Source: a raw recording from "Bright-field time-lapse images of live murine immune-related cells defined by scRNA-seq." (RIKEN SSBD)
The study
The depositors filmed single live mouse cells without labels, then isolated each with an automated cell picker and assigned its type by single-cell RNA sequencing. One set covers three cell lines (T cell, leukemia, hematopoietic progenitor), the other primary blood mononuclear cells (CD4+ T, CD8+ T and B cells).

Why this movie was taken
It is one of many single-cell recordings that pair bright-field images with a sequencing-based identity; it was not chosen for a particular event. This cell was typed as the leukemia line; the three lines appear to have been imaged as a mixture (inferred from the file name). Greyscale transmitted light, one focal plane, Nikon Ti2-E, 20x objective; brightness is optical contrast and depends on focus, not a reporter. 30 frames, 1 min apart, 0 to 29 min. The field is a 32 x 32 µm crop, enlarged 4x to 0.08 µm per pixel, with fixed contrast. The crop appears re-centred on the cell, so travel across the dish cannot be read. Any other cell in view is of unknown type. No treatment is recorded; medium, temperature and substrate are unknown.

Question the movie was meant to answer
What do the shape, outline and internal texture of this cell look like over 29 min, and do they change?

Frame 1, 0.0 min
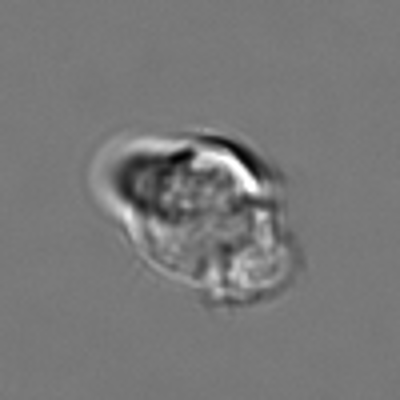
This is a single mouse leukemia cell, typed by sequencing after filming. Leukemia cells grow dispersed in blood or suspension culture, and their outline is set by a thin actomyosin cortex under the plasma membrane. Where actin polymerises the membrane advances; where myosin contracts the cortex the cell narrows or rounds; where membrane detaches from the cortex, pressure inflates a bleb. A large nucleus usually fills much of such a cell, with mitochondria and vesicles packed around it. With no label or recorded treatment, the movie probes spontaneous shape change and internal texture, not a response or a specific molecule.

At the start the cell is already irregular rather than a resting sphere, about 17 µm along its longest axis. One end swells into a broad, smooth lobe, and a smaller, granular lobe of roughly 4–5 µm projects from the opposite end behind a notch. This could be a polarised cell with a front and a trailing uropod, as in other motile leukocytes, but a bleb, or a small cell or fragment stuck to the surface, would look similar. The grainy interior probably reflects organelles and nucleus, though no nuclear border is clear. The sharp light-dark edge along one flank suggests a steep, thick margin, though focus contributes. One frame cannot show direction or viability.

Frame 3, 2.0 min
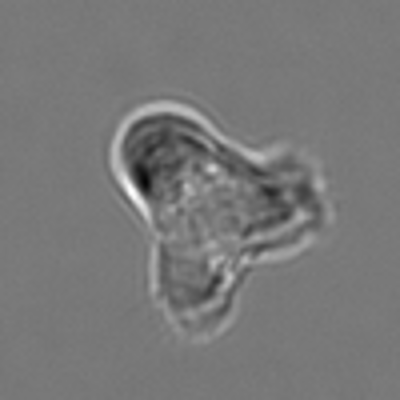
The cell is actively and quickly rebuilding its edge, which argues strongly that it is alive. By 1 min it has spread a thin, ruffle-tipped sheet about 5 µm beyond its thick body, with a straight, taut-looking margin down one flank. By 2 min that sheet is gone, the end it occupied is a smooth, rounded lobe, and two protrusions of roughly 6–8 µm diverge from the opposite side with a cleft between them.

The thin, ruffled borders suggest branched actin polymerisation pushing out lamellipodia, more than pressure-driven blebs, which are usually smooth and round; leukemia-derived HL-60 cells also push out thin, actin-filled sheets that differ from blebs (PMC5614560). Myosin contraction probably helps withdraw the lost sheet, although folding or cell rotation could also hide it. Competing protrusions suggest no stable front yet. The granular interior stays mostly in the thick body, as expected if actin-rich sheets exclude organelles.

The small lobe seen at the start no longer stands apart, so a separate attached cell now seems less likely. The thick, smooth lobe has kept its side of the cell since the start while thin protrusions come and go around it, so a blunt pole opposite active edges remains possible, though which would lead is unknown.

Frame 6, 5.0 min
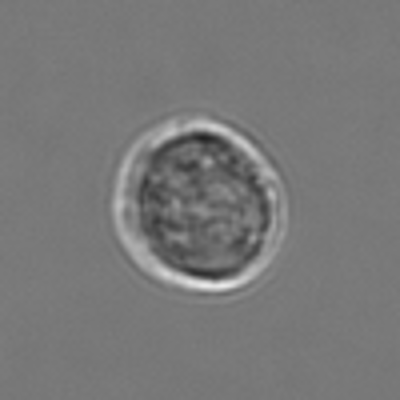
The cell gives up its competing protrusions and gathers into a nearly round body within about three minutes. Both arms shorten first, leaving a pointed tail and a small hooked tip at 3 min. By 4 min the cell is a broad oval about 17 µm long, with a round granular core of about 10 µm flanked by a smooth, organelle-poor crescent on one side and a granular lobe on the other. At 5 min only a narrow pale margin surrounds a compact body, roughly 12–13 µm across in all.

Protrusive actin has probably been dismantled while myosin tension evened out around the cortex, pulling the cell toward a sphere; weak or lost adhesion would help. Spare membrane could be stored in small folds. An elongated cell tipping end-on would also look round, and the overlapping contours at 4 min keep that possible. The core could be nucleus or thick cell body. The texture remains grainy, without obvious fragmentation, so nothing here points to death.

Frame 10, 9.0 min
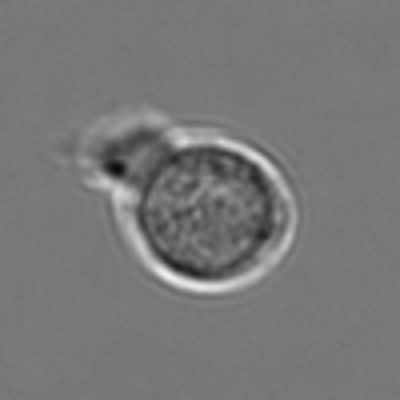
The cell has not settled into a resting sphere: it holds a compact shape for a few minutes, then pushes out again on one side. It is nearly round at 5–6 min. At 7 min its margin opens into a small cleft with a fine spike, and by 8 min the spike is gone, leaving doubled contours on that side. By 9 min a broad protrusion reaches roughly 6–7 µm from the body, while the granular core remains round and about 10 µm across.

Renewed actin polymerisation at one cortical site probably drives this extension. Its uneven, wispy border fits a ruffle or folded sheet better than a smooth bleb, although blur suggests it lies partly above or below the focal plane. The doubled contours also allow a protrusion already folded over or under the body to swing into view, so growth and rotation cannot be separated. The dark spot within it could be a fold or vesicle. The spike's brief appearance on the same side hints at a persistent active site, but one recurrence does not establish polarity.

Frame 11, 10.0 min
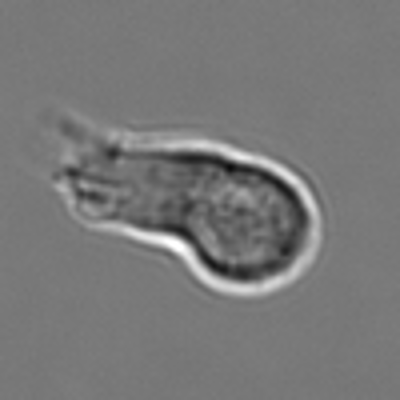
The cell has polarised in shape within a minute, drawing out from a round body with a side protrusion into a club about 22 µm long. A broad neck, roughly 7 µm wide, joins a smooth, rounded end about 9–10 µm across to a ragged tip of folds and fine projections. The protrusion still lies on the side active since 7 min, which strengthens the case for a persistent site, and its tip probably holds actin-rich ruffles.

Grainy cytoplasm now occupies much of the neck, so this is more than a thin sheet. Cortical contraction around the body could have squeezed material forward, and the rounded end did narrow, from about 11 µm. If both shapes are roughly circular in section, the club and the earlier round body enclose about the same volume, near 0.8 pL. The round body was also wider than any part of the club, so a club tipping over from end-on cannot easily explain the change alone; the cell has most likely reshaped, although some tilt may add to the length.

The dark rim of the earlier round core now runs continuously along the neck, so that rim probably marked the thick cell body rather than the nucleus. Without visible travel, the ragged tip could be a leading edge or a trailing uropod.

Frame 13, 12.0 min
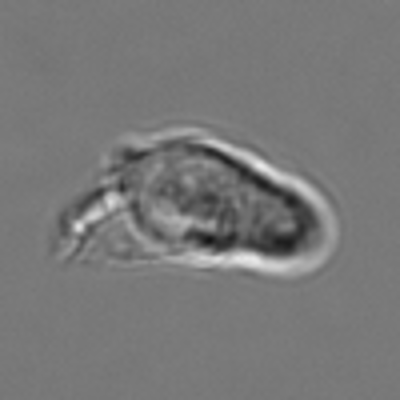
The cell keeps its long axis and moves bulk toward the ragged end, the strongest hint so far that this end leads. At 10 min the widest part is the smooth, rounded end. By 11 min the cell is pinched into three lobes, with a waist about 8 µm wide, and fine projections extend its total length to roughly 27 µm. At 12 min the broad part, holding a rounded granular domain about 8–9 µm across, lies next to the ragged end, while the smooth end has narrowed.

Local myosin contraction probably made the waists and squeezed nucleus and cytoplasm forward; other leukocytes do this as they crawl. The domain could be nucleus or just thick cell body, and rotation about the long axis could also rearrange the lobes.

At the ragged end, a thin web now spans between the body and a ridge about 6 µm long, probably a folded or spreading actin-rich sheet. Without visible travel, migration remains unproven.

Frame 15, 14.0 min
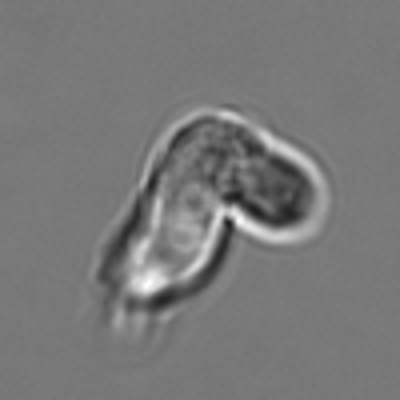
The cell pinches itself into two lobes, then bends sharply at the pinch while extending its ragged end. At 13 min a waist about 5–6 µm wide separates a small, ball-like smooth end from a larger body wrapped in folded, thin sheets. By 14 min that waist has become a deep, one-sided cleft, and a curved arm about 7 µm wide runs from the bend to a tip bearing fine projections.

Myosin contraction probably holds this waist while actin growth and cytoplasm pushed from behind build the arm. Nothing suggests division: the furrow is lopsided, and no separated chromosomes are visible. The arm's edge contrast is reversed relative to the smooth end's, so the two probably lie at different heights and the cell is bent in depth as well as sideways. That fits a cell flexing or lifting on a weak attachment, although a front that is turning could bend too.

The arm's brighter look need not mean fewer organelles, because focus would also lighten it. It holds two rings of about 2–3 µm, possibly vesicles. The rounded domain, with its dark spot at 13 min, is no longer distinct; if it was the nucleus, it has deformed or left focus.

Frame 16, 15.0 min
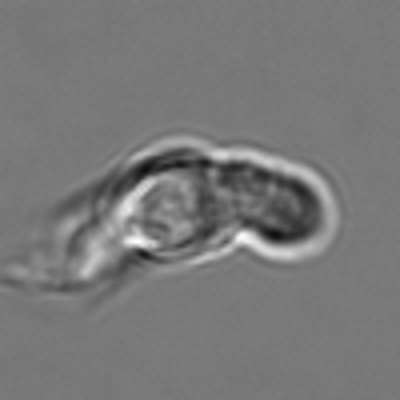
The cell releases most of its sharp bend within a minute and draws its ragged end into a long, thin veil. The deep cleft opens to a shallow notch, so local myosin tension there has probably eased; a hinged cell swinging on a weak attachment could also straighten this way. The smooth end keeps its blunt shape, about 8 µm wide, while streaked folds now taper roughly 10 µm from the thick body and run out of the crop, making the full length at least 27 µm. Actin growth probably extends this veil, but a trailing membrane tether stretched by a moving body would look similar, so the ragged end's role as front remains unproven.

A mottled, rounded domain about 5–6 µm across now fills the former arm, with grainier cytoplasm behind it. If this is the nucleus, it lies toward the ragged end, and the rings at 14 min may have been nuclear features rather than vesicles; without a label, neither is secure.

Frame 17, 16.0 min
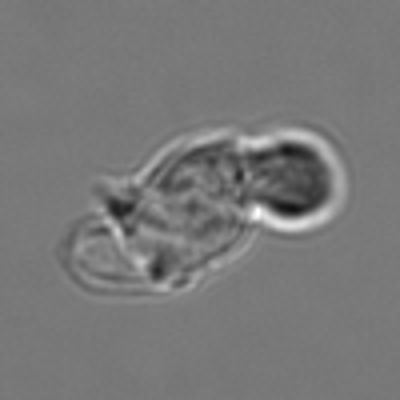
The cell replaces its long veil with a smooth, clear lobe and tightens a waist behind its main body. The streaked folds of 15 min are gone; in their place a thin-edged lobe about 6–7 µm across, nearly free of granules, sits beyond a sharp line at its base. This could be a bleb, inflated by pressure where membrane left the cortex, with the line marking the old cortex. A flat actin-driven lamella, or the veil settling into the focal plane, would look similar.

The main body is about 9–10 µm wide, with softer edge contrast and finer internal texture. Parts of this region showed reversed edge contrast at 14–15 min, so it may simply have swung close to the focal plane; flattening or a gain in adhesion is possible but not shown. The opposite end stays thick and rounds into a knob behind a waist of about 5–6 µm, probably held by myosin. A thin-edged lobe and contracted rear would fit a crawling leukocyte, and make the trailing-tether reading of the veil less likely, though travel is still unseen. The rounded mottled domain has blended into the broader texture, so its identity as nucleus stays open.

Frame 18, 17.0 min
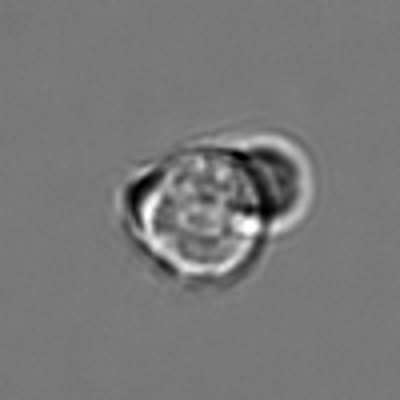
The cell abandons its stretched form and takes a compact outline within a minute, its second such collapse after the one at 3–5 min. Overall length falls from about 23 to 16 µm. The clear lobe is gone, leaving only a short wedge on that side, and the main body is now a round, steep-rimmed domain about 10 µm across. Myosin tension may have gathered the cell in as protrusive actin was lost, but tilting probably accounts for part of the shortening.

The knob persists on its original side, but the body's rim now crosses it, so the two overlap in depth. Along its free edges the body is bright inside a dark outline while the knob is dark inside a bright one, which places them at different heights. The cell has therefore probably tipped or folded over its waist, turning part of its length toward the viewer. The bright spot at the junction sits where the waist cleft was and is probably light focused by that fold, though a vacuole is possible. Coarser granules and rings now fill the body, consistent with crowded organelles or a changed focal level; no nuclear border is secure.

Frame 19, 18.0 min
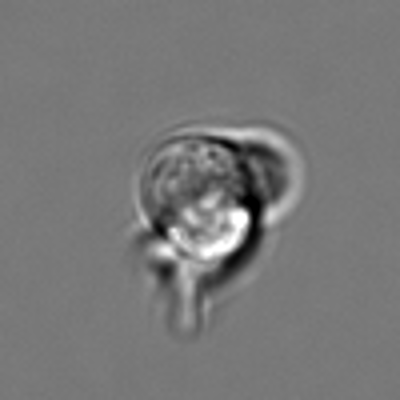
The cell keeps its compact body but sends out a new process within a minute, so the second collapse, like the first, does not end in rest. A straight, blunt process about 6 µm long and 2–3 µm wide now projects where the body margin was smooth at 17 min, while the wedge beside it is lost apart from a small stub. A smooth, curved skirt joins the process to the body, so this is probably an actin-rich sheet folded or seen edge-on. A membrane tether held at its tip would look similar, and rolling could have swung the old wedge region into this position.

The knob persists behind its groove, which suggests a more stable, contracted pole than the changing protrusive side; the process does not lie directly opposite it, so any front may be reorienting. The bright spot at the junction now broadens into a crescent along the body's rim, favouring light bent by a steep, thick edge over a vacuole. The granular interior remains without obvious fragmentation.

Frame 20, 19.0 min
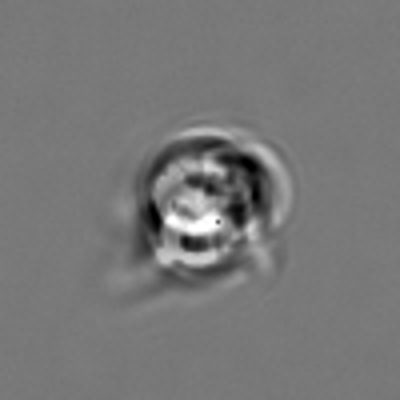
The cell draws in further, losing its straight process within a minute and pulling its knob closer to the body. It is now a near-round mass about 12 µm across, close to its size at 5 min. The knob survives only as a shallow bulge behind a small notch, so the stable, contracted pole I proposed is weaker than it looked; cortical tension may have absorbed it, or the cell may have tipped so that body and knob overlap.

Protrusion has not stopped entirely: faint, blurred folds trail roughly 3–4 µm from the side that bore the process, slanting toward the former stub. They are probably a thin actin-rich sheet lying out of focus, perhaps the process folded down, and short-lived support favours this over a firmly anchored tether.

Coarse bright and dark bands replace the finer granules, as expected if a thicker or tilted cell stacks folds in depth. This need not mean organelles were rearranged, and the pinpoint dark dot in the brightest band may be clipping rather than a granule.

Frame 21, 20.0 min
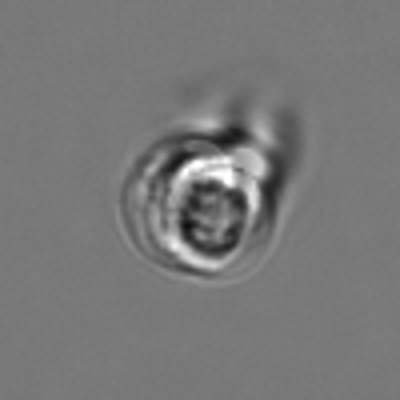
The cell stays compact in outline, about 13 µm across, but reorganises or turns over within a minute. The faint folds on its former protrusive side are gone, and blurred folds now reach about 4–5 µm from the opposite side, near where the knob was. Actin may have built a new ruffle there as the old one collapsed, but a weakly attached cell rolling over would swing existing folds round just as fast.

Nested contours now surround a steep-rimmed core about 6–7 µm wide, with a smooth, thin-edged margin outside. The core is dark inside a bright border and matches the size and contrast of the knob at 16 min, so the likeliest reading is that the cell stands nearly end-on with its knob over or under the body. The contracted pole would then have turned toward or away from the viewer rather than dissolved. A thick body ringed by a thin spread skirt could look similar. The core's mottled centre, about 5–6 µm across, could hold the nucleus, but nothing separates nucleus from the thick knob itself. A smooth, granule-free bulge of about 2.5 µm beside the core is probably a small bleb, but could be a vacuole.

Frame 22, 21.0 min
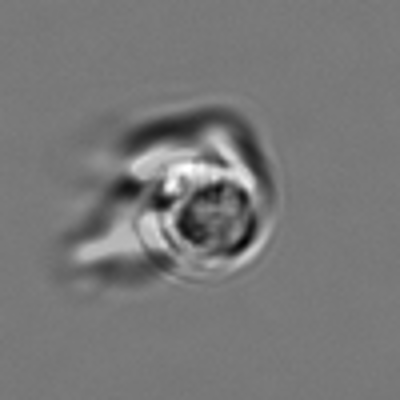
The cell throws out broad folds of membrane around a core that barely changes. A blurred process, about 5 µm long and widest at its base, now projects from a margin that was smooth at 20 min. The folds near the former knob site have become a peaked hood arching over that side of the body. Actin polymerisation is probably driving these sheets, and their blur places them largely above or below the focal plane, as expected for ruffles lifted off a surface or a poorly attached cell; HL-60 cells build such free-standing sheets without a surface to shape them (PMC5614560).

The core stays round, and its mottled centre remains about 6 µm across, so end-over-end rolling is less likely this minute. Spinning about the vertical axis could still swing folds to a new side. It also stays dark inside a bright border, as the knob was when seen from the side, so it is more likely the knob still viewed end-on than a nucleus; its persistence would then mean a lasting thick pole, with folds spreading from the body around it. The small smooth bulge is no longer distinct: a bleb may have retracted, or the hood may have absorbed or hidden it.

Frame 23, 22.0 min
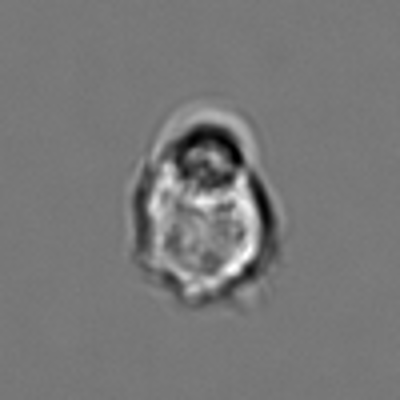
The cell loses its broad folds from view within a minute and regains a two-lobed form, about 15 µm long and 11–12 µm wide without its pale cap. The blurred side process is gone, and a steep, dark-rimmed knob about 6 µm across now sits where the hood arched, beside a body with a mottled interior about 8 µm wide. The knob matches the core of 20–21 min in size, in its dark edge within a bright border, and in its mottled centre. The cell has therefore most likely tipped over from nearly end-on, swinging the same knob out to the side. Ruffle actin may also have been dismantled while cortical myosin kept the knob round.

On this reading the contracted pole persisted through the compact phase, and the jagged opposite margin, with small stubs, fits a remaining protrusive side. Knob and body still have opposite edge contrast, so they lie at different heights and the cell remains tilted. A smooth, pale crescent caps the knob; it could be thin, organelle-free cytoplasm or an optical halo. The mottled core of 20–21 min was then the knob rather than a nucleus lying in the body.

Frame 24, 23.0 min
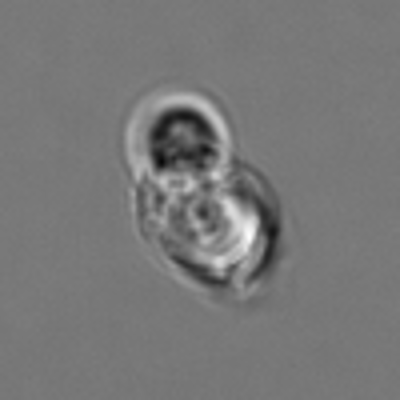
The cell sharpens its two-lobed form, pushing or swinging its knob clear of the body while the opposite margin smooths. A notch now cuts in beside the knob, and total length, including the knob's pale border, grows slightly, from about 16 to 17–18 µm. Myosin at the junction probably tightens a waist and forces cytoplasm into the knob, although flexing or tipping could expose the same outline.

The pale crescent now wraps most of the knob. The knob is dark within a bright border, whereas the body is bright within a dark one, so the two probably lie at different heights; that favours a halo over the organelle-free cap I considered at 22 min, though a thin bleb remains possible.

At the far end the jagged stubs give way to a smooth edge with one narrow slit, probably folded membrane as ruffles withdraw. Concentric arcs around a dark spot now fill the body; they could be a nucleus with a nucleolus, but nested folds or diffraction would look similar.

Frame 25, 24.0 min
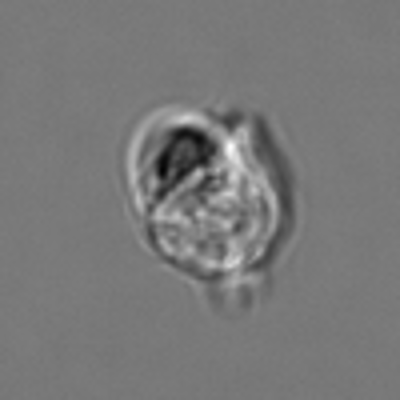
The cell pulls its knob back against the body and pushes out membrane elsewhere, so its two-lobed form again lasts only a minute or two. The main mass shortens to about 14 µm, and an oblique, nearly straight boundary replaces the waist, as if the knob were pressed or folded onto the body. Easing myosin tension at the waist would allow this, but tipping that overlaps the lobes would look similar. A blurred fold about 10 µm long now runs along one flank to a free tip beside the knob, and a faint process of about 3 µm emerges where the slit was. Both are probably actin-rich ruffles out of focus, so withdrawal at that end was brief.

The knob's pale border now stands unevenly off its dark core, enclosing a grey strip up to about 2 µm wide. That favours a thin, organelle-poor margin over the halo I preferred at 23 min. The body's concentric arcs give way to coarse mottling, which weakens the nucleus-with-nucleolus reading.

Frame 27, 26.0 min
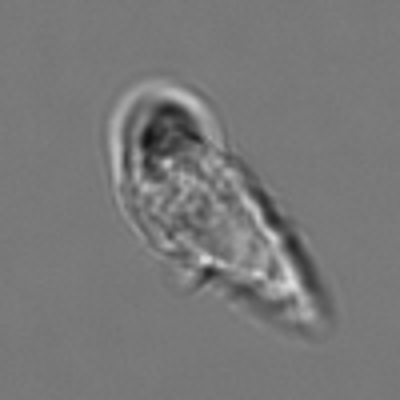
The cell leaves its compact state and stretches out again, its first marked elongation since the collapse at 17 min, with new folds and bulk extending mainly opposite the knob. From about 14 µm, it reaches 23–24 µm by 25 min as two pleated, pointed folds split by a cleft. By 26 min these give way to one tapered arm with a nearly straight, taut flank, leaving a small stub beside it; total length is about 25 µm.

Branched actin probably drives the folds, with one taking over or the two merging, while myosin narrows the body and pushes cytoplasm into the arm. Tipping into the focal plane could add length, and the swing of the arm could be steering or pivoting on a weak attachment.

The knob stays blunt, again supporting a front–rear axis, though without visible travel either end could lead. The oblique boundary at its base fades by 26 min, so it was probably a fold that opened. Finer granules now fill the body, with a smoother patch near the arm; this could follow flattening, but one flank has faint edges and the other reversed ones, so a tilted body crossing the focal plane would show the same. No nuclear border is secure.

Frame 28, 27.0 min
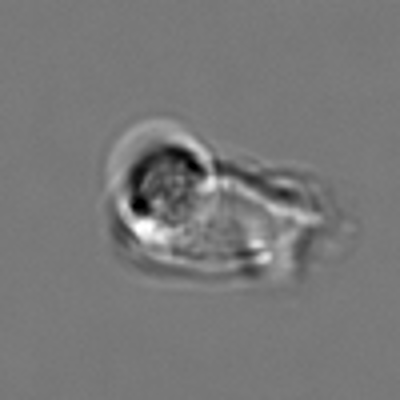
The cell retracts its long arm within a minute and rounds up its knob, so this elongation lasts only about two minutes, far shorter than the stretched phase of 10–16 min. The main cell shortens from about 25 to 17–18 µm, leaving a blunt end with a thin web and faint wisps that carry the total to about 20 µm. Arm actin has probably been dismantled while myosin drew the cell in; the remaining veil suggests some actin sheet persists. The long axis also swings by roughly 35–40°, which fits pivoting on a weak attachment or a redirected protrusion.

The knob is now a steep, ball-like lobe about 6–7 µm across with a notch on one flank, larger than its dark core at 26 min. Cytoplasm pushed back from the arm could have filled it, although tipping upward would also make it look rounder. Its mottled interior contrasts with the smoother, flatter-looking body; it could hold the nucleus, but no border is secure. A smooth cap up to about 2.5 µm thick covers its free side, again allowing a bleb or thin margin, with a halo still possible.

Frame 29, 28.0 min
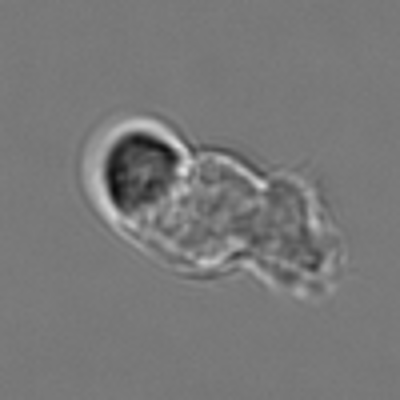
The cell stretches out again within a minute and carries bulk cytoplasm as well as thin membrane toward the end opposite the knob. Tip to tip it lengthens modestly, by about 3–4 µm to 22–23 µm, but the new material is thick. The web and wisps of 27 min give way to a granular lobe roughly 7–8 µm across, edged by folds and fine projections, beyond a two-sided waist about 6 µm wide. The result is a three-lobed form much like that at 11 min. Actin growth probably extends the folded tip while myosin tightens the waist and pressure moves organelle-rich material through it; tipping into the focal plane could add to the gain.

The knob stays dark and blunt, but its inner border now grades into the body and its flank notch is less isolated, so it looks like a thick continuation of the cell rather than a separate ball. Its cap has narrowed to a bright, even band, shifting the balance back toward a halo, although a retracted bleb would also fit. Fine granules spread through the body, whose faint edge suggests it lies near the focal plane, with no secure nuclear border.

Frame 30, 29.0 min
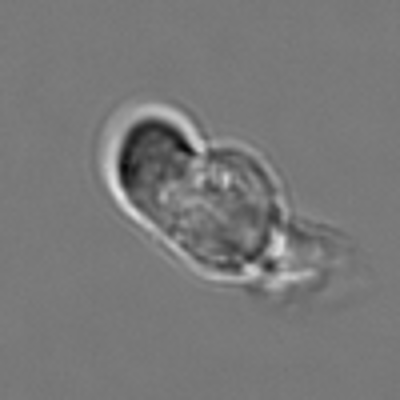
The cell draws its granular lobe back into the main body within a minute, leaving mostly thin, folded membrane beyond it. The two-sided waist of 28 min is gone. A fuller body with a continuous dark rim now ends at a blurred, wispy veil reaching about 6–7 µm further, so total length stays near 22–23 µm. Myosin at the waist has probably relaxed while cortical tension pulled cytoplasm back, and actin or membrane folds persist in the veil. A lobe tipping out of focus would look similar.

The knob broadens into the body along one smooth flank, keeping a notch only on the other, so it is one end of the cell rather than an attached neighbour. The bright band around it continues along that flank, favouring a halo over a bleb. No nuclear border is secure.

Over 29 min the cell repeatedly elongates and gathers in without visible division or death. Its knob-to-fold axis recurs, but migration remains unproven.

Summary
A leukemia cell's shape reflects a balance between actin, which extends membrane, and a myosin-tensed cortex, which gathers the cell in; adhesion determines whether shape change becomes travel. None of these is labelled, so their roles here are inferred.

This cell stayed active throughout. It remade its protrusions within 2 min, then gathered from an irregular, 17 µm form into a near-round body of 12–13 µm by 5 min. It began protruding again at 7–9 min and remained mostly stretched from 10 to 16 min, reaching at least 27 µm at 11 and 15 min, with a smooth, blunt end opposite ragged folds (12 min). Its outline collapsed at 17 min and stayed mostly compact until 24 min, while still making short-lived processes (18 min), broad folds (21 min) and a two-lobed form (22–23 min). It lengthened to about 25 µm by 26 min, shortened at 27 min, and stretched again at 28–29 min.

The rounding at 5–9 min and the stretch at 10 min are probably real reshaping: the round body is wider than the club that follows, and both enclose a similar estimated volume. Tipping matters more from 14 min, when blunt end and body often show opposite edge contrast (14, 17 and 22–23 min) and so lie at different heights. At 20–21 min the blunt end was probably seen end-on. No division or death was visible.

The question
The movie answers clearly for outline, and partly for true shape and internal texture. Outline changes strongly and repeatedly: irregular at 0 min, near-round at 5 and 19 min, elongated at 10–16, 25–26 and 28–29 min, and two-lobed at 23 min. It combines smooth, steep margins with changing folds, webs and narrow processes, as at 12, 18 and 29 min.

The interior remains granular. It looks coarser or banded in several compact frames (17–19 min) and finer in some where the body lies near focus (16, 26 and 28 min). These differences partly follow thickness and focus, so they do not establish organelle rearrangement. No nuclear border is secure. One cell cannot show what is typical of the line; of two other leukemia-line cells from the same study, one changes shape much like this one and the other stays nearly round.

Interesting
1. A blunt end recurs opposite a fold-rich end (12, 26 and 29 min). This could mean a lasting front–rear axis. Confidence is moderate for the recurrence, because the blunt end is probably only turned toward or away from the viewer at 20–21 min, and low for which end leads. Uncropped tracking with live F-actin and myosin reporters would test it.

2. Length changes by roughly 5–8 µm within a minute (16–17, 24–25 and 26–27 min). This could reflect contraction and protrusion with little anchorage, or tipping. Confidence is high for the change in outline and low for its cause; opposite edge contrast at 17 min makes tipping a likely part of that one. Faster three-dimensional imaging on adhesive and non-adhesive surfaces, with and without myosin inhibition, would separate these.

3. Waists accompany shifts of granular bulk toward the folded end (11–12 and 28 min), which the cell draws back at 29 min. Cortical squeezing may move cytoplasm, and perhaps the nucleus. Confidence is low to moderate. A live DNA dye with membrane and myosin labels would show whether myosin gathers at the waist before material moves.

